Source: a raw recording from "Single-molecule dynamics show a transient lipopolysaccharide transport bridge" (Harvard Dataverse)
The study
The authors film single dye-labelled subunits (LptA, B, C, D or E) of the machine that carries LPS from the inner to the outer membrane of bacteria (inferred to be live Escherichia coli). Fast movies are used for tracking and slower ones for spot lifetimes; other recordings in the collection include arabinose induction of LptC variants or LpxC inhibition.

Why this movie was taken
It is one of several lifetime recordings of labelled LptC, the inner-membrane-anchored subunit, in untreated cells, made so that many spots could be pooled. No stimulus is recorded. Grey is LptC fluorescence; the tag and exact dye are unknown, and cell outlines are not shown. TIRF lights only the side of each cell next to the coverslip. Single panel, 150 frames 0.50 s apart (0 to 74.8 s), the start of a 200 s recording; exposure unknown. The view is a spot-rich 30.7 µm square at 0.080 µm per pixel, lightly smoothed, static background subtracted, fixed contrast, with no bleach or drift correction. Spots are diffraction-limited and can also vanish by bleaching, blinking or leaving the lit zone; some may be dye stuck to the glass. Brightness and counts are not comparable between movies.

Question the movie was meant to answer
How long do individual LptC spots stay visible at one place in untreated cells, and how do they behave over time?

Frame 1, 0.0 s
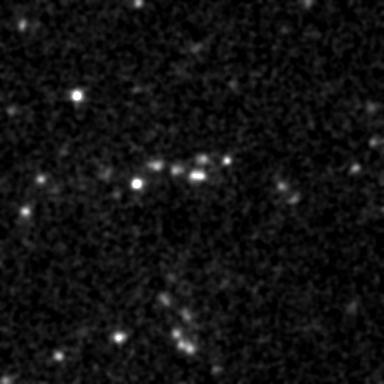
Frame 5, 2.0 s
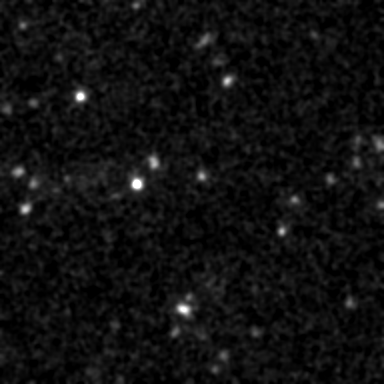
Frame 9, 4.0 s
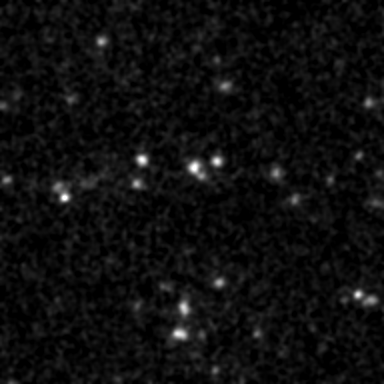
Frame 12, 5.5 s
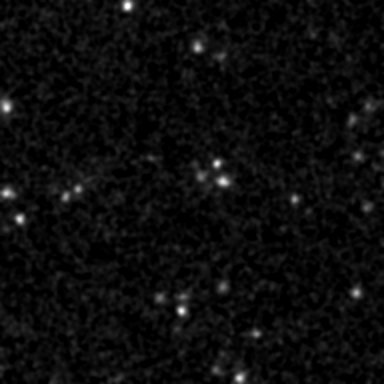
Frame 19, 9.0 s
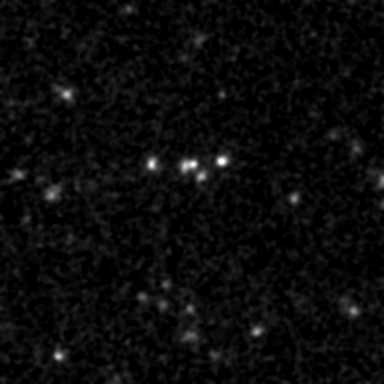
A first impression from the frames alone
An in-lane LptC place is held for about 15 s, then occupied again after a gap. Seen: a dim compact LptC keeps its place from about 1 to beyond 16 s while others move around it. The same place is occupied at the start and again from about 35 to 40 s. Inference: of the longest holds, this is the only one among mobile LptC, so it is the best candidate here for a long-lived bridge whose LptC is replaced. A blinking dye stuck beneath the cell remains possible, particularly since its brightness resembles that of the dim off-lane fixed spots.

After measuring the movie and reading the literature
Fixed LptC spot fades, then briefly brightens again
One stationary spot among moving LptC molecules fades gradually but stays faintly visible in 17 of the 19 frames of its supposed gap, then brightens for about 5 seconds, so this movie does not show a place being emptied and filled by a replacement molecule.

Tests that replacement would need could not be run: no partner channel, binding-deficient LptC or dye-only movie was available, and no diffusion was simulated. What follows concerns one site in one movie.

The first reader saw LptC hold a place for about 15 s, leave, and be succeeded at 35-40 s, suggesting a transport bridge whose LptC is replaced. The fixed spot is genuine. It sits among mobile LptC and is held for frames 1-47, about 23 s. The second bright episode, frames 71-81, is also seen.

The empty interval is not. In the supposed gap, frames 48-66, the site stays above threshold in 17 of 19 frames. The same measure reads near zero in all six dark windows of five other fixed sites, and no other pixel in the lane comes close. A dim remainder lasts to the end. The first reader had five stills from this interval, and the dim spot is easy to miss.

The fading is gradual. In six of six control events a stepped change fits clearly better than a smooth one; here the two fit equally. Several dyes bleaching in one immobile spot would do this, but that is untested. The starting brightness is no more than many single spots in the lane, and the step fit finds extra steps in three of six controls, so dyes cannot be counted. Five of eight inspected fixed sites also lose light around frames 33-50. Depth or focus may contribute, although this site began fading earlier than its neighbour at 294,199 and did not share its return.

Does a return to the same place imply recruitment? My first count suggested a small excess in lanes, but it included spots that had never gone out. Requiring a real fall in light, 3 of 32 crowded and 6 of 59 isolated LptC sites re-light, with no difference (p=1.0). The event also occurs in the LptA and LptB movies. One measurement goes the other way: the second episode lasts longer than at any of 1,197 other lane pixels. A passing LptC may therefore have paused there, but the expected shift in position is not significant (p=0.28).

The nearest paper opened shows blinking molecules recounted at one place, with far shorter dark times and true gaps. The source paper could not be read, so it may treat this.

Seen: one fixed spot, gradual fading, a persistent remainder, one brief re-brightening. Untested: the number of dyes and what caused the brightening. Replacement is not supported.

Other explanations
1) Fixed object moving in depth, turning, or a shared focus change, about 30%. For: starting brightness fits one molecule; five of 8 fixed sites dim around frames 33-50 and two return near 100. Against: this site fades earlier than 294,199 and does not follow its return.
2) One dye blinking on the glass, about 10%. For: isolated sites re-light, 6 of 59 in LptC movies. Against: remainder present in 17 of 19 gap frames, graded loss.
3) Bridge site whose LptC left and was replaced, about 6%. For: bright LptC comes within about 3 px just before (frames 66-68); second run exceeds all 1,197 lane pixels. Against: no empty interval; crowded LptC sites re-light no more often than isolated ones (3/32 and 6/59, p=1.0); no partner channel.
4) Remaining probability about 9%: unresolved, including a constant dim non-LptC feature with one LptC held on top. The persistent signal to frame 150 allows this.
A passing LptC pausing over the dim spot is a possible cause of the brightening under several of these. A position shift would support it, but the drift-corrected shift (-0.85, -0.10 px; n=13 and 5) is not significant (permutation p=0.28).

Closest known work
Nearest opened: PMC3144238 (passages). Same: a molecule can go dark, reappear in the same spot and be counted twice. Differs: mEos2, dark times of tenths of a second, and true dark gaps, whereas this site stays dimly lit. It supports the principle only.
PMC12498426 (opened, passages): same machine and a cited LPS-dependent bridge lifetime; differs, in vitro NMR, no place-reuse test.
PMC10794137 (opened, passages): same LPS transport bridge; differs, an antibiotic that traps it, no single-site imaging in the passages read.
PMC8336786 (not opened; opening seen): stepwise photobleaching to count molecules in aggregates; differs, amyloid-beta.
PMC10842706 (source): could not be opened.
Left as new: no established biological result; one unexplained re-brightening at one site.

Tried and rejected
My first re-light test was faulty: it counted interrupted detections of lit spots as returns. Replaced by a test requiring an actual fall in light; the supposed in-lane excess disappeared. The label 'in-lane' there is only a count of nearby detections, not a cell outline; 294,199 and 195,67 fall in the intermediate class, and 58,356 (lit, dark about 8 frames, lit) was too short a gap to count.
Several dyes as a firm conclusion: weakened by the brightness comparison and by extra steps in 3 of 6 controls. Position shift: p=0.28, dropped. Lamp fading as the whole cause: not supported by 294,199 holding level while this site faded, but a shared contribution remains. The bright reference 221,162 saturates and cannot rule out modest lamp loss.
A noise-scaled detection threshold gave over 120 spots per frame late in the movies and was discarded. Fits overlapping mobile neighbours were excluded.
Not run or not possible: simulated diffusion; two-colour LptD; binding-deficient LptC; dye-only control; raw, unclipped frames.
Processing: the clip is 75 s of 200 s, cropped, 2x enlarged, smoothed, background-subtracted and clipped at 255. These could merge close neighbours and hide brightness, and a static remainder may depend on background handling, but a smooth background cannot itself make a compact peak. My medians could turn intermittent presence into a steady spot; 17 of 19 single frames argue against that. The first reader saw only five stills from frames 48-66, which can explain the apparent gap.

